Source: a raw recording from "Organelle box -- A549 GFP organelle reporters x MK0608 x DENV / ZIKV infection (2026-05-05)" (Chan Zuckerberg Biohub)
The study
Live A549 human lung adenocarcinoma cells, each well with one GFP organelle marker (SEC61B, TOMM20 or G3BP1) and one mCherry virus reporter, are filmed with or without dengue or Zika virus, and with MK-0608 (an inhibitor of viral genome replication) or its solvent DMSO.

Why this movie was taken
It is one of 10 fields of well G4 (Zika virus, DMSO); with this marker, uninfected wells with DMSO (G2) or 30 µM MK-0608 (G3) were also filmed. It was not chosen for what it shows. Top left: GFP-G3BP1, a stress-granule marker (maximum projection, perhaps not the cells' whole depth). Top right: label-free phase, one plane. Bottom left: mCherry pAL17, a ZIKV translocation sensor; from general knowledge, such sensors are anchored in the endoplasmic reticulum and enter the nucleus once cut by the viral protease. Bottom right: merge, GFP green, mCherry magenta. Spinning-disk confocal, 0.353 µm per pixel. Four frames, at 0, 6, 12 and 18 h after the first; filming began a few hours after virus addition, dose not given. Cells can move, divide or detach unseen between frames. Gamma 0.7, fixed contrast; bright parts can saturate. No bleaching, drift or focus correction.

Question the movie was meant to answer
Do the distributions of G3BP1 and the sensor, and the cells' appearance, change over 18 h in the Zika-infected well, and if so when and in which cells?

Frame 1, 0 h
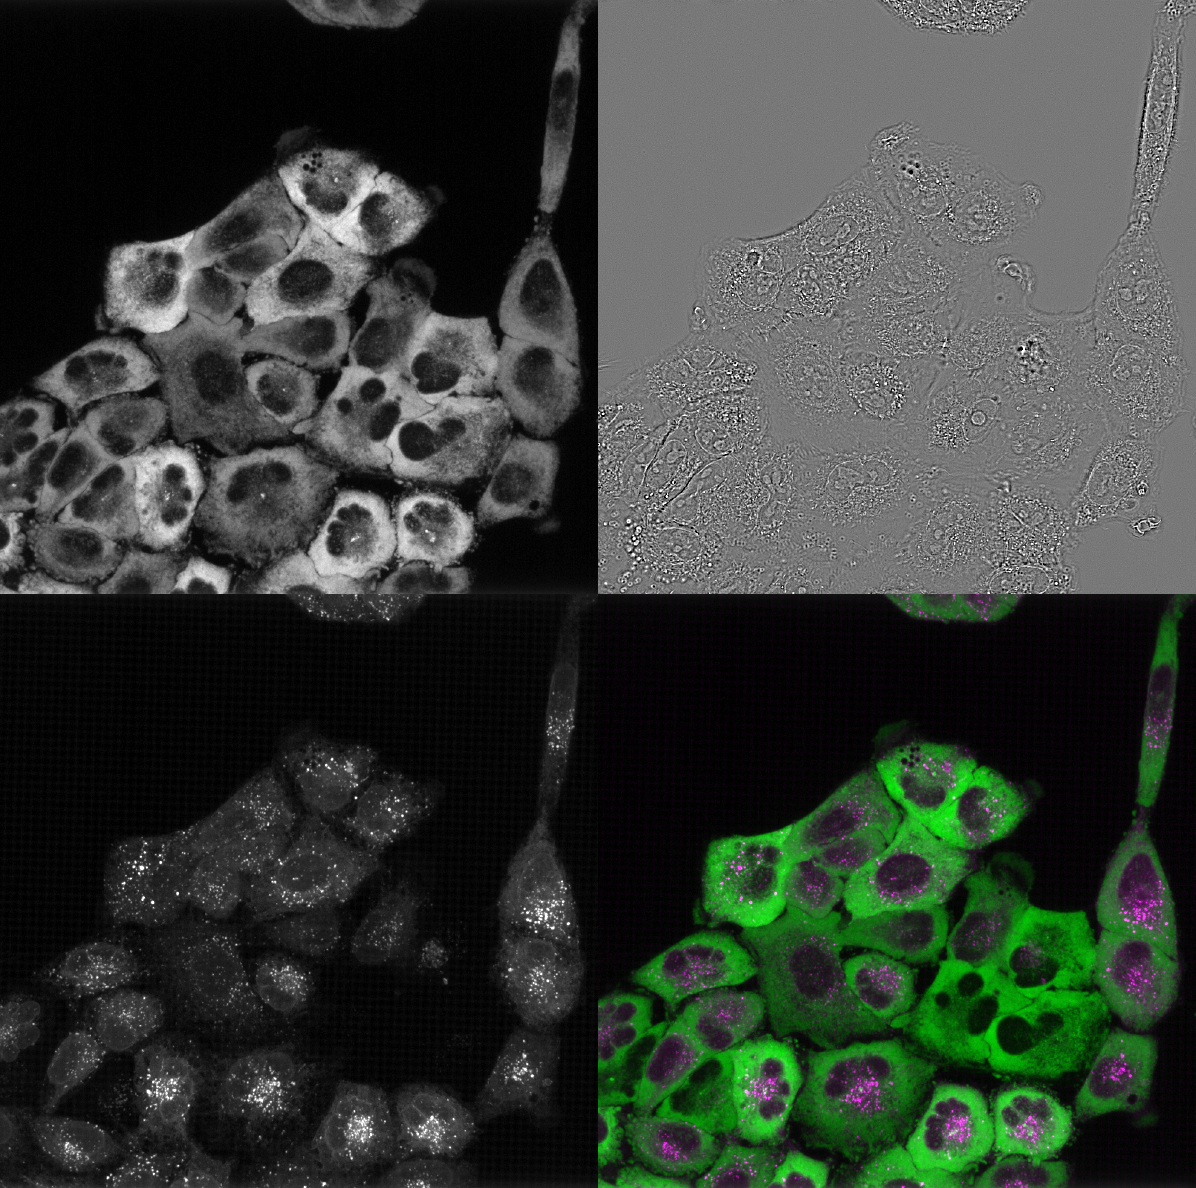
These A549 lung epithelial cells carry two reporters that could reveal Zika infection. G3BP1 is an RNA-binding protein, normally dispersed in the cytoplasm. When translation initiation stalls, it condenses with mRNA and 40S subunits into stress granules, which Zika is known to suppress in other work [PMC5531678, PMC6613768]. The pAL17 sensor should be held on the ER until the viral NS2B-NS3 protease cuts it and frees mCherry to enter nuclei. DMSO leaves genome replication unblocked, so the movie asks whether either reporter moves.

The cells form a cohesive, spread patch, and nearly all keep G3BP1 diffuse and out of the nucleus, so no widespread stress-granule response is under way. Several cells have one or a few small bright G3BP1 foci beside the nucleus, too few and too central for a typical stress-granule array. Many nuclei are lobed or multiple, curving around the cell centre. Uninfected cells filmed alongside have the same juxtanuclear foci and lobed nuclei, so neither marks infection.

The sensor lies mostly in perinuclear puncta, perhaps lysosomal or aggregated protein, over a dim haze that outlines some nuclear envelopes, as an ER-anchored protein should. Its median nucleus-to-cytoplasm ratio is about 1.2, within the uninfected range of 1.0 to 1.2, so most cells show no detectable cleavage yet. Two dim central nuclei already exceed 2, which could be leak or early cleavage. A few right-central cells show almost no sensor, so they cannot report protease. Infection is therefore unproven here.

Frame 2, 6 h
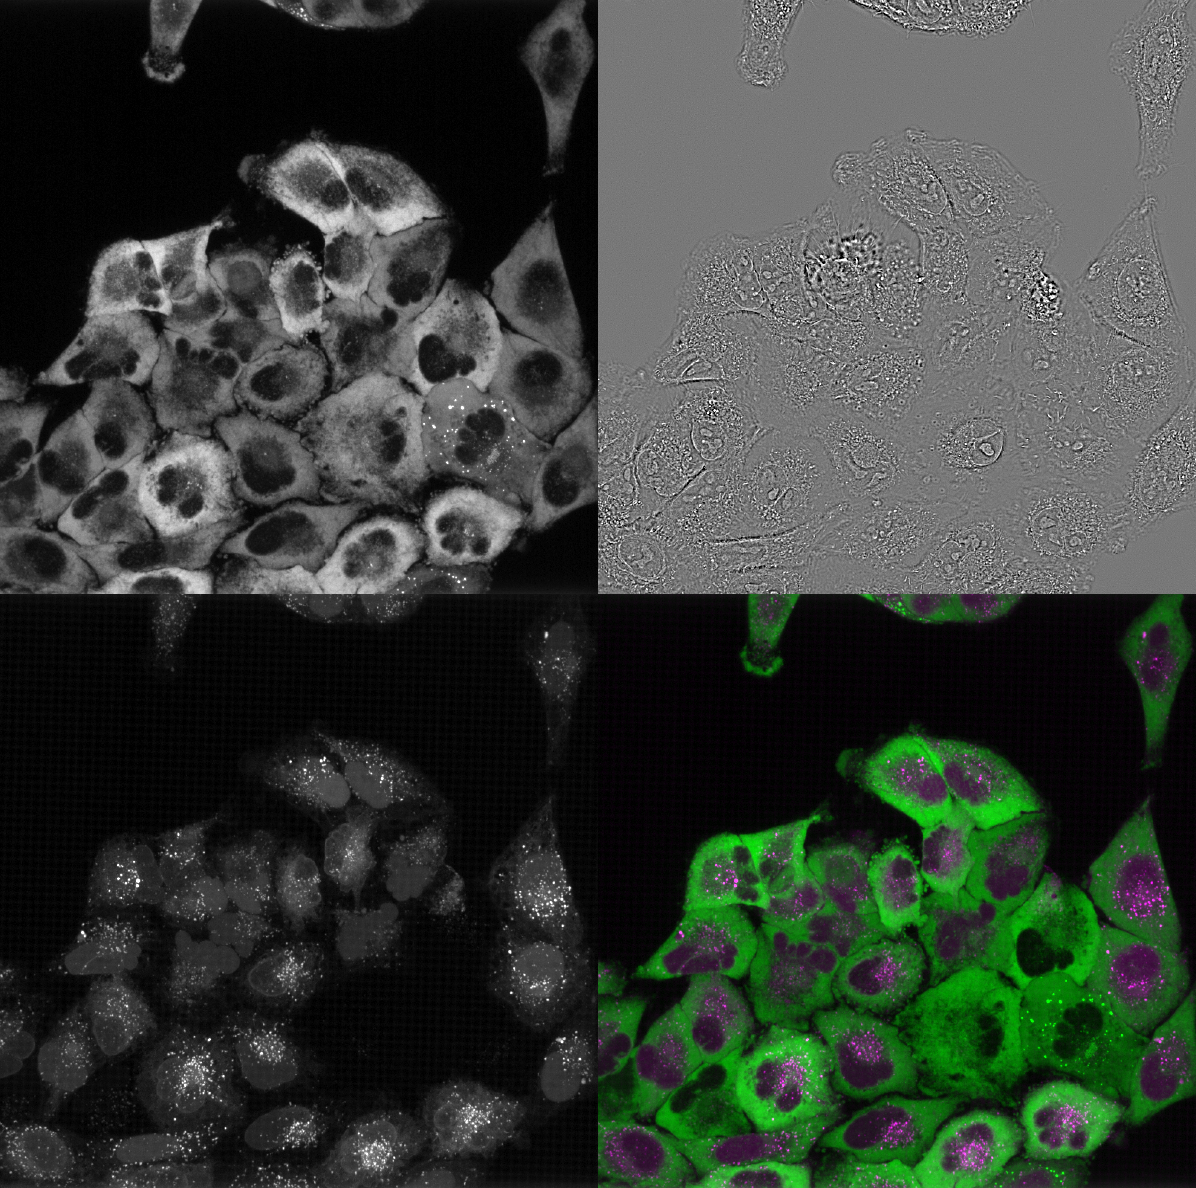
Between 0 and 6 h the sensor moves into the nuclei of many cells, as expected if Zika's polyprotein has been translated and its NS2B-NS3 protease is cutting the ER anchor. Nuclei that were faint or indistinct now stand out as evenly filled shapes in the upper pair, the central multilobed cells and along the left. The median nucleus-to-cytoplasm ratio rises from about 1.2 to 1.9, and nuclei with a ratio above 2 go from about 6% to 44%, while uninfected cells filmed alongside stay at 1.0 to 1.2. Early cleavage is therefore much more likely than baseline leak. The response is uneven: several lower and central cells still show a rimmed, unfilled nucleus. G3BP1 stays largely excluded from the filled nuclei, which argues against a general loss of nuclear-envelope integrity, and the perinuclear puncta persist.

Most cells with nuclear sensor still keep G3BP1 diffuse. One lower-right cell has assembled dozens of scattered cytoplasmic granules, and cells cut by the bottom and top edges have several each. No uninfected cell examined forms such an array, so the lower-right cell is probably infected although it has almost no sensor to report protease. Translation there has probably stalled, for example through eIF2α phosphorylation. Nuclei in several central cells are deeply lobed, but uninfected nuclei are too, so this need not be viral.

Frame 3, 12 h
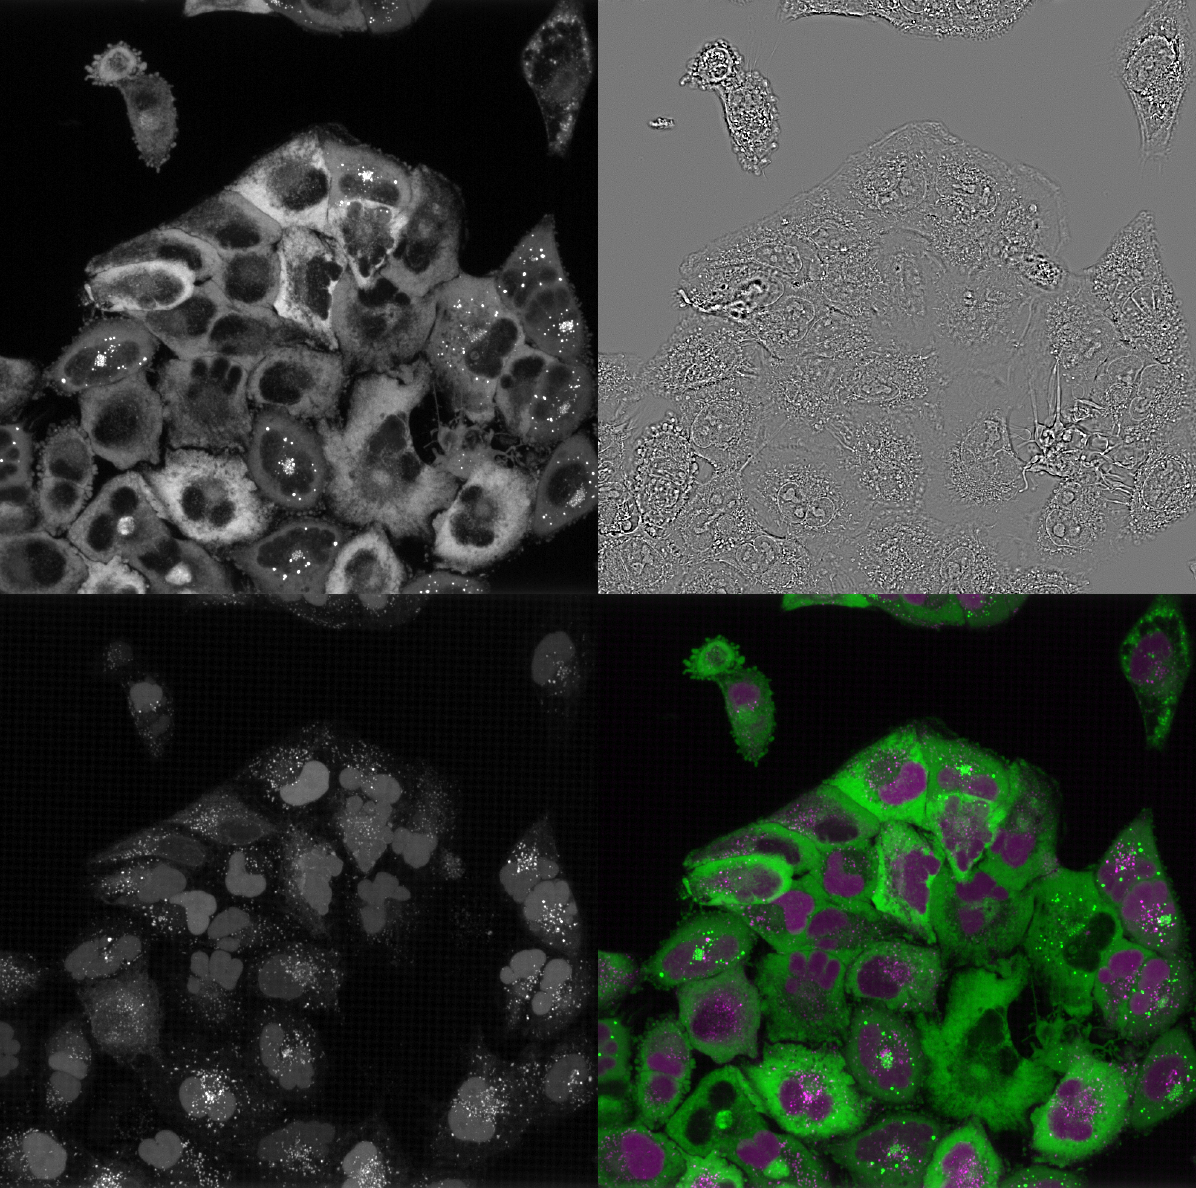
Between 6 and 12 h two responses spread together: the sensor keeps entering nuclei, and G3BP1 condenses in many more cells. The median nucleus-to-cytoplasm ratio doubles from about 1.9 to 3.8, as nuclei brighten and the cytoplasmic haze drains. Uninfected cells keep their haze, so this fits continued NS2B-NS3 cleavage of the ER pool. Puncta are sparser too, but they also thin out in uninfected wells, so that loss is not specific.

About a dozen cells now carry bright G3BP1 granules, most with nuclear sensor, including the right-hand cell of the upper pair. Some granules are scattered through the cytoplasm, but several cells also pack them into a cluster beside or between the nuclear lobes. Probably viral RNA or ER stress has activated an eIF2α kinase such as PKR or PERK, so any viral block is incomplete. Smaller RNase L-dependent bodies, which also contain G3BP1 and form in A549 cells given double-stranded RNA [PMC7008361], are an alternative. Many cells with strongly nuclear sensor still keep G3BP1 diffuse, so cleavage does not by itself predict condensation. Two lower-left cells hold a single juxtanuclear G3BP1 mass 4 to 6 µm across, more like an inclusion than a stress-granule array.

Where the first granule-bearing cell lay, a collapsed remnant with retraction fibres suggests that this cell died. The sensor-poor cell just above, diffuse at 6 h, has since formed granules of its own.

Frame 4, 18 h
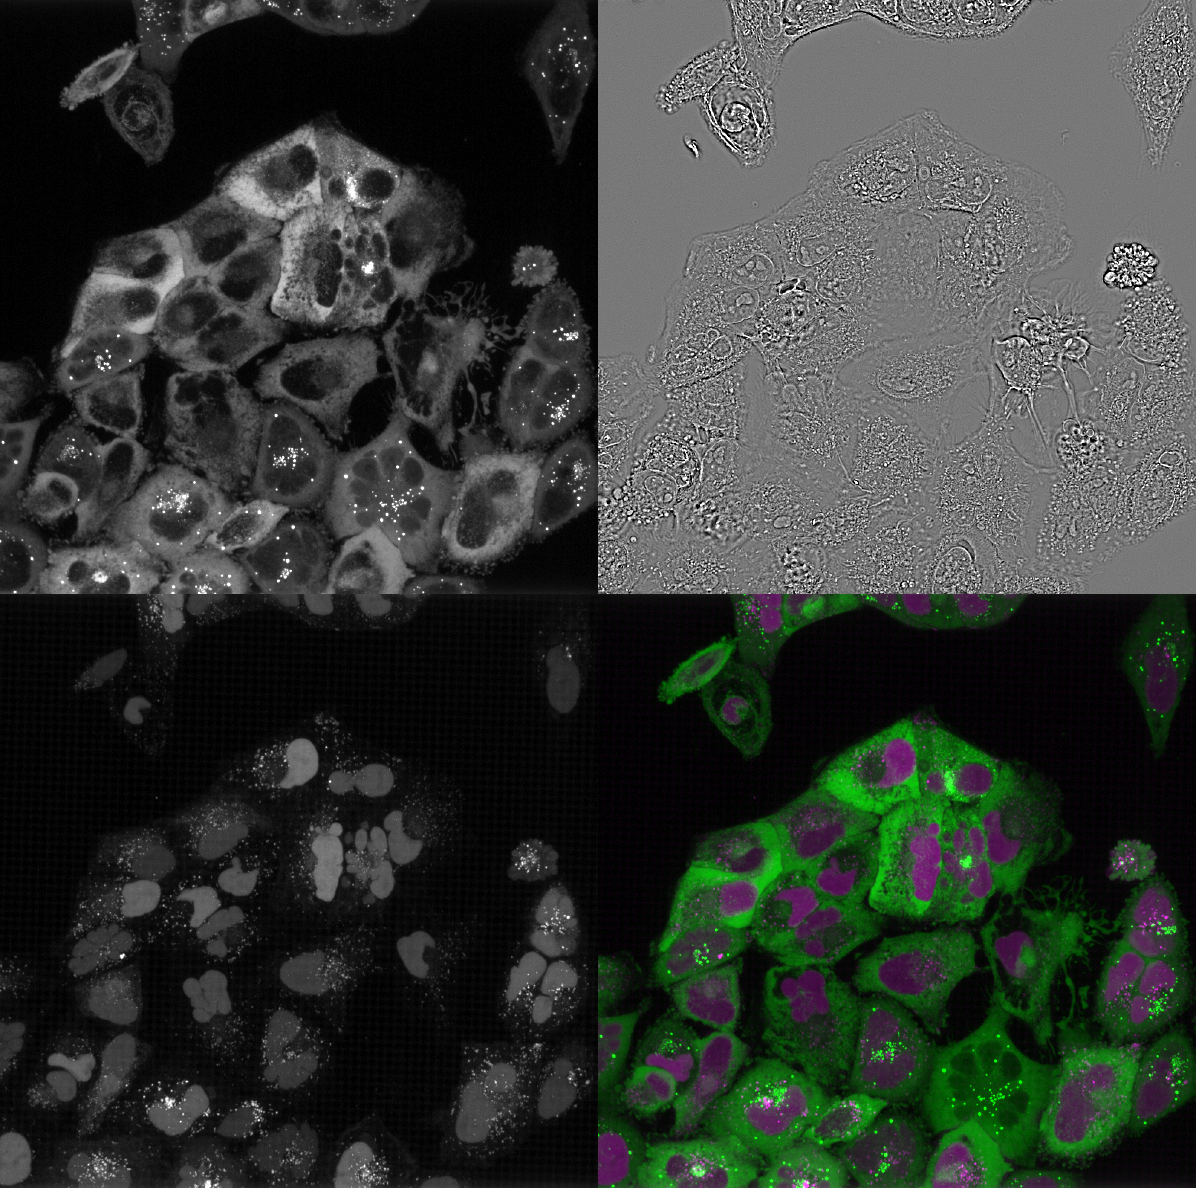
Over the last 6 h the sensor converts in most of the remaining cells and G3BP1 granules spread further. The median nucleus-to-cytoplasm ratio reaches about 5, and more than 80% of nuclei with scorable sensor now exceed 2. Upper-left cells whose nuclei were barely brighter than cytoplasm at 12 h now have more clearly filled nuclei, fitting late infection or slower NS2B-NS3 accumulation. About twenty cells now carry G3BP1 granules, counting those cut by the frame edges. One lower-left cell that had nuclear sensor but diffuse G3BP1 at 12 h now packs granules beside its nucleus, so condensation can follow cleavage by hours. Yet most upper-left cells remain diffuse.

The left and central granular cells keep their foci, suggesting sustained stress, although granules could dissolve and reform between frames. A sensor-poor lower cell also has granules among petal-like nuclear lobes. Uninfected cells filmed alongside make no granule arrays, so it is probably infected but unable to report protease.

Near the right-hand patch one cell has rounded and blebbed. By position it is probably the patch's uppermost granule-bearing cell, and it still holds a few G3BP1 foci and sensor puncta. Another cell with nuclear sensor has retracted beside a fan of fibres. This is probably injury or death in infected cells, but rounded cells also occur in uninfected fields, so these few cases cannot be assigned to Zika.

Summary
In these A549 cells, the ER-anchored sensor reports viral protease and G3BP1 condensation reports stalled translation or RNA sensing. Once Zika's polyprotein is made, NS2B-NS3 should cut the sensor, freeing mCherry to enter the nucleus. Separately, viral RNA or ER stress can activate an eIF2α kinase, and G3BP1 then condenses with untranslated mRNA.

At 0 h the sensor was mostly perinuclear puncta and haze, and G3BP1 was largely diffuse, as in uninfected cells. By 6 h many nuclei had filled with sensor, while only about three cells held granule arrays. By 12 h nuclear sensor was stronger and wider, and about a dozen cells had granules, most with nuclear sensor. By 18 h most sensor-bearing cells had converted and about twenty had granules, yet many converted cells kept G3BP1 diffuse. The median nucleus-to-cytoplasm ratio of the sensor rose from about 1.2 to 1.9, 3.8 and 5.0. Nuclear signal roughly doubled while cytoplasmic haze halved, fitting release from the ER. Cleavage therefore probably precedes a stress response that only some cells mount. Collapse or retraction appeared at 12 and 18 h, and blebbing of a rounded, granule-bearing cell at 18 h.

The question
Yes for both reporters. Sensor relocation is clear in many cells by 6 h, strengthens at 12 h and includes most sensor-bearing cells by 18 h, with some upper-left cells late. G3BP1 condensation begins in isolated cells at 6 h and spreads at 12 and 18 h, along the left, bottom, centre, right and top; most upper-left cells stay diffuse. Visible injury is limited to a few cells.

Three uninfected fields (two DMSO, one MK-0608) kept a flat ratio of 1.0 to 1.2 and formed no granule arrays, while two other fields of the infected well repeated both changes. Both responses therefore go with infection, although each condition is one well. The MK-0608 well is uninfected, so dependence on genome replication stays untested. Six-hour gaps prevent exact timing and tracking of many cells, and sensor-poor cells cannot be scored for protease. Injury is too rare here to assign to Zika.

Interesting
1. G3BP1 granules gather in a juxtanuclear zone between nuclear lobes in some cells at 12 and 18 h. In other work Zika replication vesicles cluster at the microtubule-organizing centre of A549 cells inside a vimentin cage [PMC13288479]. Lobed nuclei alone are not evidence of this, because uninfected cells have them too. Stain dsRNA, NS3, vimentin and γ-tubulin in both wells.

2. Condensed G3BP1 takes different forms: scattered granules, juxtanuclear clusters and, in two cells at 12 h, single masses 4 to 6 µm across. They may be different assemblies or stages of one. Zika-induced stress granules in RNase L-knockout A549 cells contain PABPC1 [PMC10830107], whereas RNase L-dependent bodies are smaller and rounder [PMC7008361]. I am moderately confident the forms are distinct. Stain PABPC1, p-eIF2α, dsRNA and p62, compare RNase L-deficient cells, and film every few minutes.

3. Granules also form in cells with almost no sensor, and in none of the uninfected cells examined, so infection probably reaches cells that the sensor cannot score. The right-central group had three such cells: one was granular at 6 h and probably collapsed by 12 h, one became granular by 12 h, and one appears granular at 18 h. Confidence in these identities is moderate. Stain NS3 or dsRNA at the end of filming to score every cell.

